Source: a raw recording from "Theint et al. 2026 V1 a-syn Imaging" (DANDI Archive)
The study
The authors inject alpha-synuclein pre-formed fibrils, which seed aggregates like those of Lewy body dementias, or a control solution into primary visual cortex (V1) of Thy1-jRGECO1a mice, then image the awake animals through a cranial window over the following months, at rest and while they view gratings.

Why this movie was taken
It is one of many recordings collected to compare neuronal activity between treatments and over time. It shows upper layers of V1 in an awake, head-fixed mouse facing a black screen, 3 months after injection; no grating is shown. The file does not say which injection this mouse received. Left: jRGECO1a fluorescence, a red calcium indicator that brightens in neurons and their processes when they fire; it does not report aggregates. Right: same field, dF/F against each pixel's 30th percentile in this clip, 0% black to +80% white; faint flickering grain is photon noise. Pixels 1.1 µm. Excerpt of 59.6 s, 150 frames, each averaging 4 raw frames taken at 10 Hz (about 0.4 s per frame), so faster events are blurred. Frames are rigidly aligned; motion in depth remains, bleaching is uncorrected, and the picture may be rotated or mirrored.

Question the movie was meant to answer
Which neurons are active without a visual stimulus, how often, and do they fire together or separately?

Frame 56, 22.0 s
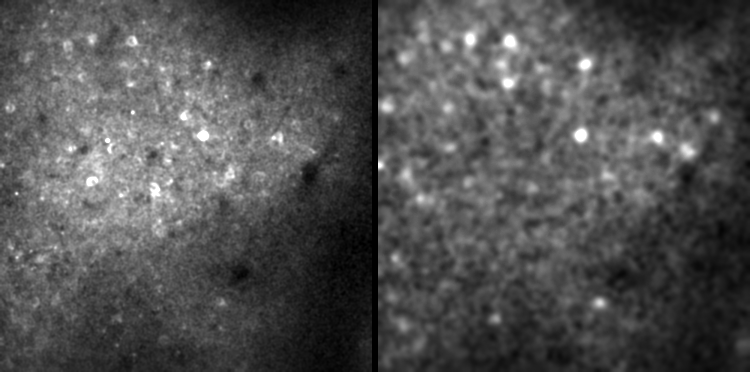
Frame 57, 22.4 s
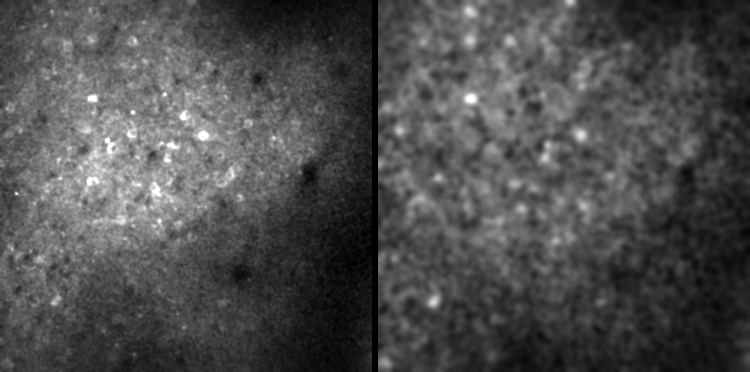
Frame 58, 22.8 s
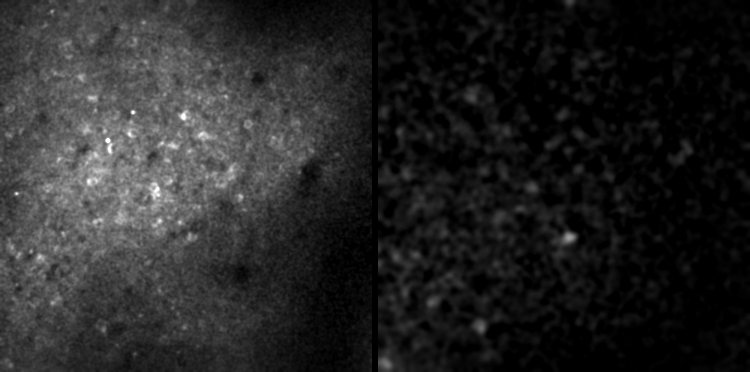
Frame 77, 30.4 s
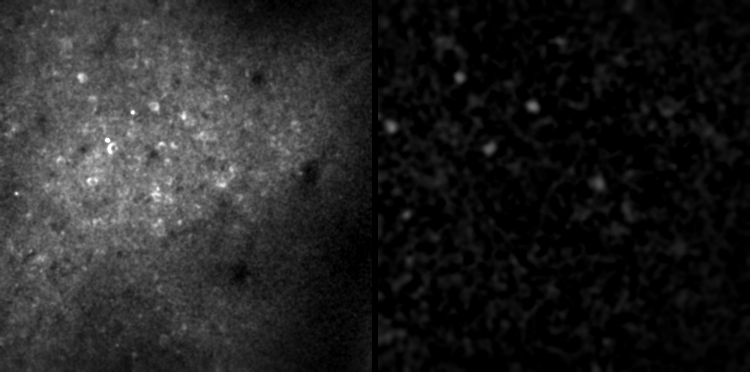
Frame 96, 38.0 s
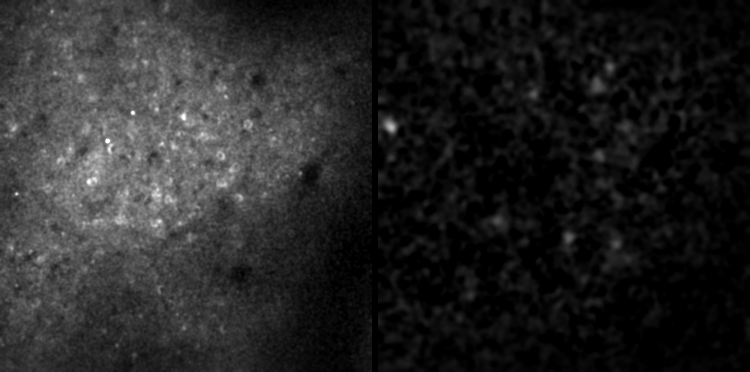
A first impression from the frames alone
A small local cluster is active before two broad barrages and may lead them. Seen: three neighbours are weakly up at 45.6 s, before the broad neuropil rise at 46.4 s. Members of the same group are faint at 56.0 s and up at 57.6 s, before the rise at 58.4 s. The notes also record some cells of the 22.0 s event faintly up at 21.6 s. The notes describe recurrence and staggered recruitment, but not a consistent order. Inference: locally connected cells could help ignite a barrage, or could have a lower threshold for the same rising drive. Two clear precedents are few, and the 0.4 s frames blur true onset order.

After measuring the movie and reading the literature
A neuron trio joins some barrages slightly early
In a resting mouse's visual cortex, two or three neighbouring neurons brightened up to about two seconds before 3 of 5 moments when the whole field lit up, but many other cells also started early and one minute of film cannot show that the trio leads.

The decisive tests cannot be run: 10 Hz onsets, more events, and stimulation of the cells. Corrected for picking the trio by eye, its early onset is not significant (p 0.18).

What is seen: three neighbouring neurons, within about 50 um, brighten around field-wide rises, and two or more start early in 3 of 5 of them (22.0, 46.4, 58.4 s). This is above noise. The first reader's "group" is not constant: B, C and a fourth cell D at 45.6 s, A and C at 56-58 s. At 10.4 s only C joins, with no lead; at 53.2 s only A fires, and it is off at the peak.

Evidence for a lead: 8 of 10 trio participations start early, against 39 of 70 by other cells. Their onset ranks are earlier than chance before correction (p 0.009-0.050), and C is the only one of 114 cells early and participating in three events. Run backwards in time, the trio shows no such asymmetry.

Evidence against: much of the effect rests on 58.4 s (z falls from 2.04 to 1.26 without it), and no compact triple passes correction. The trio's correlation with the field peaks at zero lag and is symmetric. Its past does not predict distant activity. Three of seven trio onsets precede no broad rise, although two coincide with small ones. These lag tests catch a consistent one-frame lead but would miss a lead in only three events, so they weaken a lead without excluding it.

My inference is a shared drive that builds over one to three frames: distant neuropil is already slightly up beforehand. The drive and any wiring are untested. A modest local co-activity remains after removing the shared signal (p 0.023), though again the trio was chosen by eye.

None of five other movies shows a significantly early triple; one had too few events to test. The same cells could not be found in this mouse's earlier sessions.

Processing matters. Averaging four frames hides order within 0.4 s, one minute is a fifth of the session, and depth motion is uncorrected: static structure fits worse at three of the peaks (z -2.8 to -4.3), so motion may add to the broad rises. It does not readily explain separate somatic events.

The nearest opened paper, a V1 model (PMC10275485), proposes that early firing marks igniting cells, from 41 events and with >200 Hz imaging advised. Left as new is one suggestive example. The source paper could not be opened and treatment is unknown, so nothing here bears on alpha-synuclein.

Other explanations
1. The trio ignites barrages. For: two or more members early in 3 of 5 events; uncorrected rank p 0.009-0.050; time-reversed control not early. Against: 2 of 5 events lack it (27, 134); 3 of 7 onsets precede no broad peak; no prediction of far activity; corrected p 0.18. Causation needs stimulation, which cannot be run here. About 6%.
2. Lower threshold for the same drive. For: same early ranks, and field already slightly raised. Against: members differ between events and corrected p 0.18. Not separable from ignition at 0.4 s. Another distant cell (203,137) ranks about as early in 4 events, which favours scattered low-threshold cells over a special cluster. About 15%.
3. Depth motion or brightness change makes much of the broad rises. For: fit of static structure to the mean drops at the peaks (z -4.3, -3.2, -2.8 at 56, 117, 147; r -0.57 with the field), sharpness also falls (r -0.85, a check, partly expected because it is divided by brightness), vessel and dark border vary too. Against: active-cell count tracks the field (r 0.77); the one mostly unclipped static punctum does not scale with it (slope 0.23; two others are clipped, uninformative). Brighter neuropil could itself lower the structure fit. About 14% as main cause; some contribution is more likely than that.
4. Chance overlap picked out by eye: counted inside the best explanation.

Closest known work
Nearest opened: PMC10275485 (passages), a V1 layer 2/3 model in which cells firing early in spontaneous ensemble events are hypothesised to be better pattern-completion cells. Same hypothesis; it used 41 events and recommends >200 Hz imaging, against 5 events at 2.5 Hz here.
PMC3704672 (opened): consistent burst leaders in cultured cortical networks. Same idea; in vitro, many bursts, electrode timing.
PMC8376248 (passages): spontaneous coactive ensembles in awake mouse V1 layer 2/3. Same kind as the trio's co-activity; onset order not seen in the passages read.
PMC4492006 (passages): ongoing activity of awake-rat superficial pyramidal cells in cascades of varied size, correlation falling with distance.
PMC13171287 (abstract only): strongly and weakly population-coupled cells in macaque V1/V4.
PMC8643497 (abstract only): cortical dysfunction in a synuclein seeding model; this mouse's treatment is unknown.
Left as new: only one further example of a small co-active group, with a suggestive, uncorrected early onset in 3 of 5 events.

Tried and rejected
Consistent lead by cross-correlation: none, but underpowered for 3 of 5 events. Prediction both ways: none. Onset-rank permutation: p 0.009-0.050 uncorrected, 0.18 corrected. Any leading cell or patch in five movies: best-cell p(max) 0.08-0.93, patches p 0.54-0.93. Registration to earlier sessions failed, with a working positive control. Neighbours in general are not more correlated (mean residual r -0.008 at 14-30 px, 0.023 at 30-50 px). Not runnable: 10 Hz onset order, the other 80% of the session, stimulation. One script stopped on an indexing error after its first two tests; the rest were rerun in a check.

